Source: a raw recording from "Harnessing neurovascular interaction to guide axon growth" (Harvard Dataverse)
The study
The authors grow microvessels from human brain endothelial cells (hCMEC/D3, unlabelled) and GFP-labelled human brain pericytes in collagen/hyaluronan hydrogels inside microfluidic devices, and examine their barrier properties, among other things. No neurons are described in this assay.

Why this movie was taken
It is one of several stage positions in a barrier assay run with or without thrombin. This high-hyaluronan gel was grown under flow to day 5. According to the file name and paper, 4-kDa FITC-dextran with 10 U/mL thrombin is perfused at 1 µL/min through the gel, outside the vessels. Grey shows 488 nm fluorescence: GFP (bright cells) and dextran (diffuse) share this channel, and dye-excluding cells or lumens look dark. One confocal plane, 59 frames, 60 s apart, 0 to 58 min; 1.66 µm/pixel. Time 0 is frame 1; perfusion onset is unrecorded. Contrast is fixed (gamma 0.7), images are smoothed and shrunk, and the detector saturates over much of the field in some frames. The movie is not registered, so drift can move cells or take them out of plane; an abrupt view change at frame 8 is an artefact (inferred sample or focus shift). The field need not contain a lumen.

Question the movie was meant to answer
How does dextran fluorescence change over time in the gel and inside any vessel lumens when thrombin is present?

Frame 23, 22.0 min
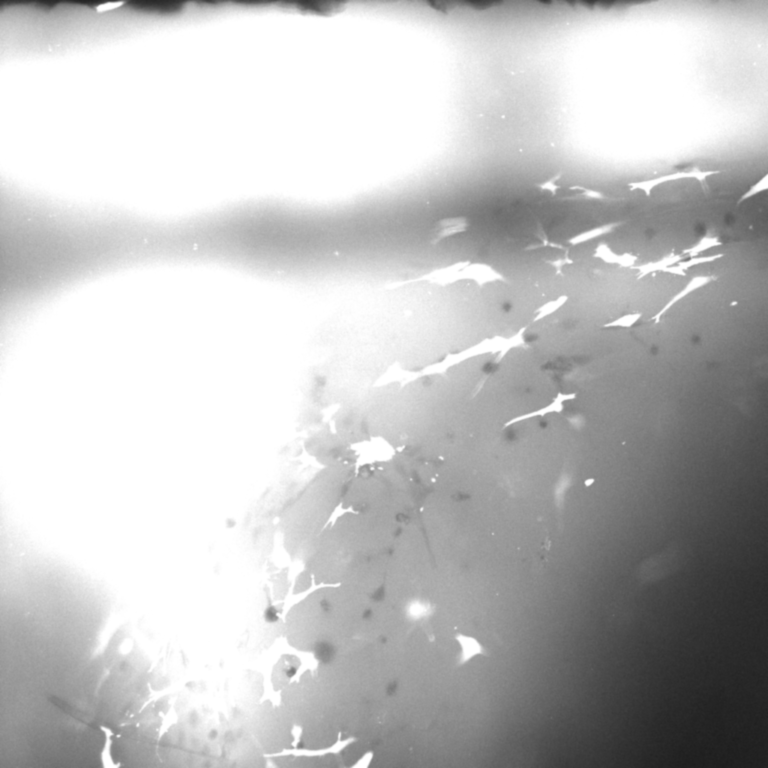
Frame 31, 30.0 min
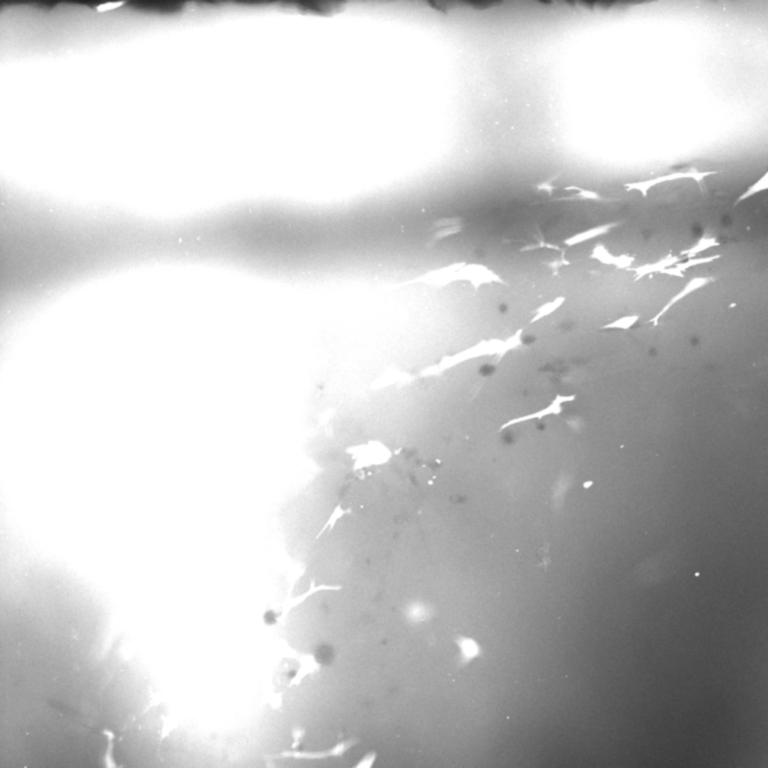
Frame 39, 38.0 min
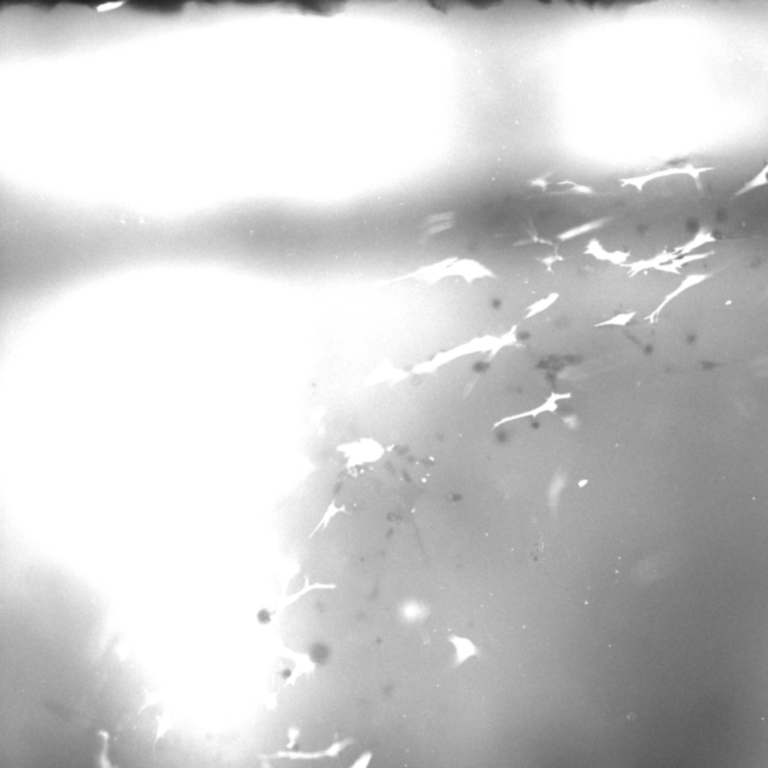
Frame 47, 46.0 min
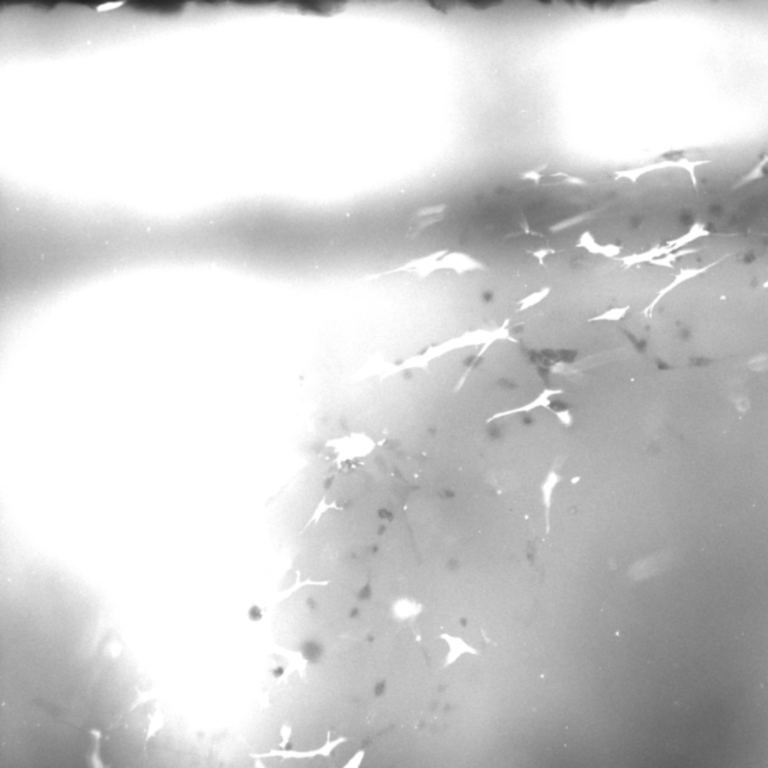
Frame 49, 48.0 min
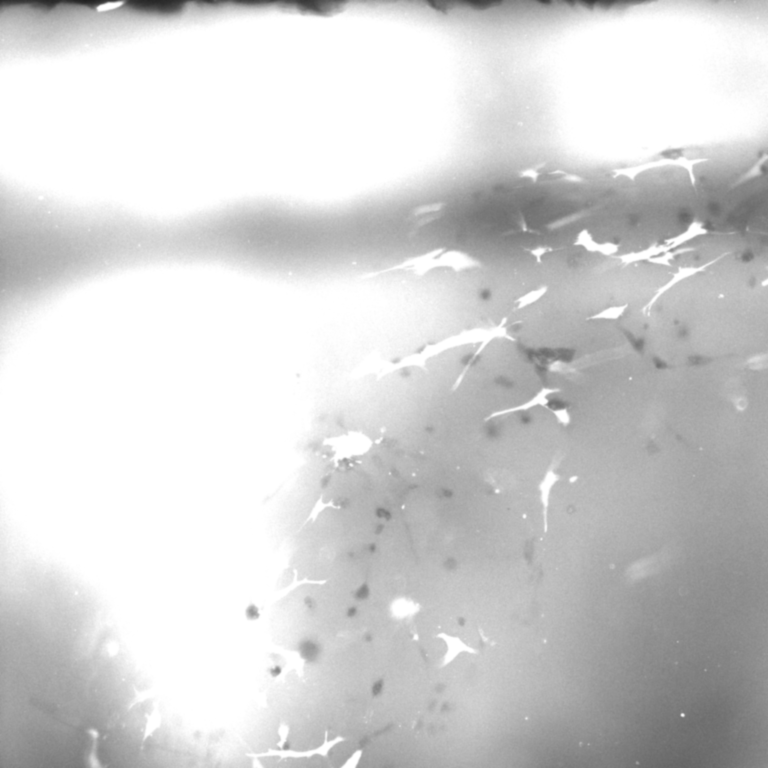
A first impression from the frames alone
Matched focal planes favour a real dye loss and refill on the far side. The notes left open whether the 13-20 min dimming came from dye-poor fluid or from the plane leaving a dye-rich layer. The same cells are in similar focus at 18-19 min and at 44-48 min, yet the far side is much darker in the earlier pair. Inference: focal position alone cannot set that brightness, so dye concentration there (or in the adjacent light path) probably fell and then recovered.

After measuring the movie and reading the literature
Dye beside the gel dims, then returns
In one perfused device, four camera positions show dye beside the cell-filled gel dimming strongly and then returning over about half an hour; the return cannot be explained by which layer of gel was in view, while the earlier loss is probable but less firmly shown.

The question was whether the dark spell beside the gel was real dye loss or a change in what the confocal plane sampled. Two tests that would settle it are missing or inconclusive: there is no depth stack, and the test of the fall itself fails to discriminate once matching error is allowed. The refill is firmer than the fall.

The brightness pattern is certain. The main far-side patch drops from 491 at frame 13 to 70 at frame 21 and reaches 403 at frame 49; the same spot in two overlapping fields agrees. All four fields belong to one device.

I matched late frames to early ones by the cells in view. In 40 of 40 comparisons, ten late frames in each of four fields, the late far side was brighter than at every acceptable early match. For frames 40-46 the smallest margin was 2.4-5.1 times depending on field. The first reader's latest pair is less clean: frame 49 fits frames 16-19, giving 1.4-4.3 times. Thus brightness is not set by gel layer alone, and dye increased with time.

The premise that focus or stage drift moved the cells needs care. The wall seen in field02 stays within 0.15 pixel from frame 8, while the gel moves smoothly by up to about 50 um, including through frames 8 and 50. So the gel moved laterally against the device. Whether depth was constant is not known, because a wall can look alike at several depths.

For a genuine fall, moving specks in the fluid of fields 05 and 06 vanish in the dark frames. Injected specks of fixed brightness were recovered 39-40 times in 40, although specks that dim with the dye would be missed in field05. Against a simple sideways washout, most positions in main and field02 fall fastest at the same time, frames 17-18; only field06 shows a clear right-to-left sequence. The right end of the upper channel dims too. Settling of dye below the plane therefore remains a strong alternative. I give 70% to a real fall and recovery, split 40% sideways exchange and 30% layering.

I withdraw much of the idea that one pressure event drove both dye and gel. Gel motion began before dye arrived, reversed after the dye minimum and ignored the frame-50 arrival.

No projection or averaging in time made this pattern: it is a single plane and every frame was used. Smoothing, gamma, 8-bit depth and saturation limit the ratios, and frames 8 and 50 onward are partly saturated. Optical slice thickness is unknown.

Two other devices filled steadily but are unmatched, so nothing is claimed about thrombin. The passages read in the paper do not report the event. Low-flow pump instability is known (PMC7231304). The value is as a caution for this assay.

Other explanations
1. The plane changed relative to a static dye-rich layer, with later filling of all depths (about 15%): allowed by the inconclusive fall test and by the fall coinciding with gel motion (frames 13-21); a focal rule alone, without change in time, fails 40 of 40 matched comparisons. Wall stability and speck loss count against it, neither decisively.
2. Dye-poor gel moving into the plane (about 7%): the dark area in field06 has no visible cells and has mobile specks before and after.
3. Attenuation in the light path (about 5%): not testable.
4. Lamp, gain, thrombin or cell biology together (about 3%): compartments change differently, and the strongest change is in cell-free fluid. Thrombin was not tested by a matched control.
The remaining 70% is the best reading (40% sideways exchange, 30% vertical layering).

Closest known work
PMC6379421 (source, passages read): same assay; no dye loss-and-return or gel motion in the passages read.
PMC7231304 (opened, passages): nearest known cause; syringe pumps at low flow make pressure pulses and flow fluctuations. Differs: no gel, dextran or 30-min recovery. What is left as new is only this example in a gel barrier assay; the link to pumping is inference.
PMC10539030 (opened, passages): pressure-controlled flow in collagen gels measured with dextran; no such event seen.
PMC7617951 (opened, passages): gel-chip gradients, hysteresis in advection; no such event seen.
PMC8602347 (abstract only): unstable microfluidic flow as a known problem.

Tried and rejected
Vignetting (same place, three fields). Lamp or gain (compartments differ). A check's single-best matches as precise ratios (replaced by tolerance ranges). Double-ratio proof of the fall: inconclusive. Wall sharpness as proof of fixed depth: too weak. Frame-to-frame speck persistence as proof by itself: lag-1 7/332 and 7/272 equals lag-3 chance 6/230 and 4/174, which does mean no detectable stationary specks. Main-field specks: about half stationary, unused. Field06 as an independent depth: its frame-22 cells match field02 frame 9 (NCC 0.61), so the gel layers differ, but non-uniform gel motion would do the same. Wall before frame 8: invisible, untested. A right-to-left front in all fields: only field06 shows it clearly, field05 partly.

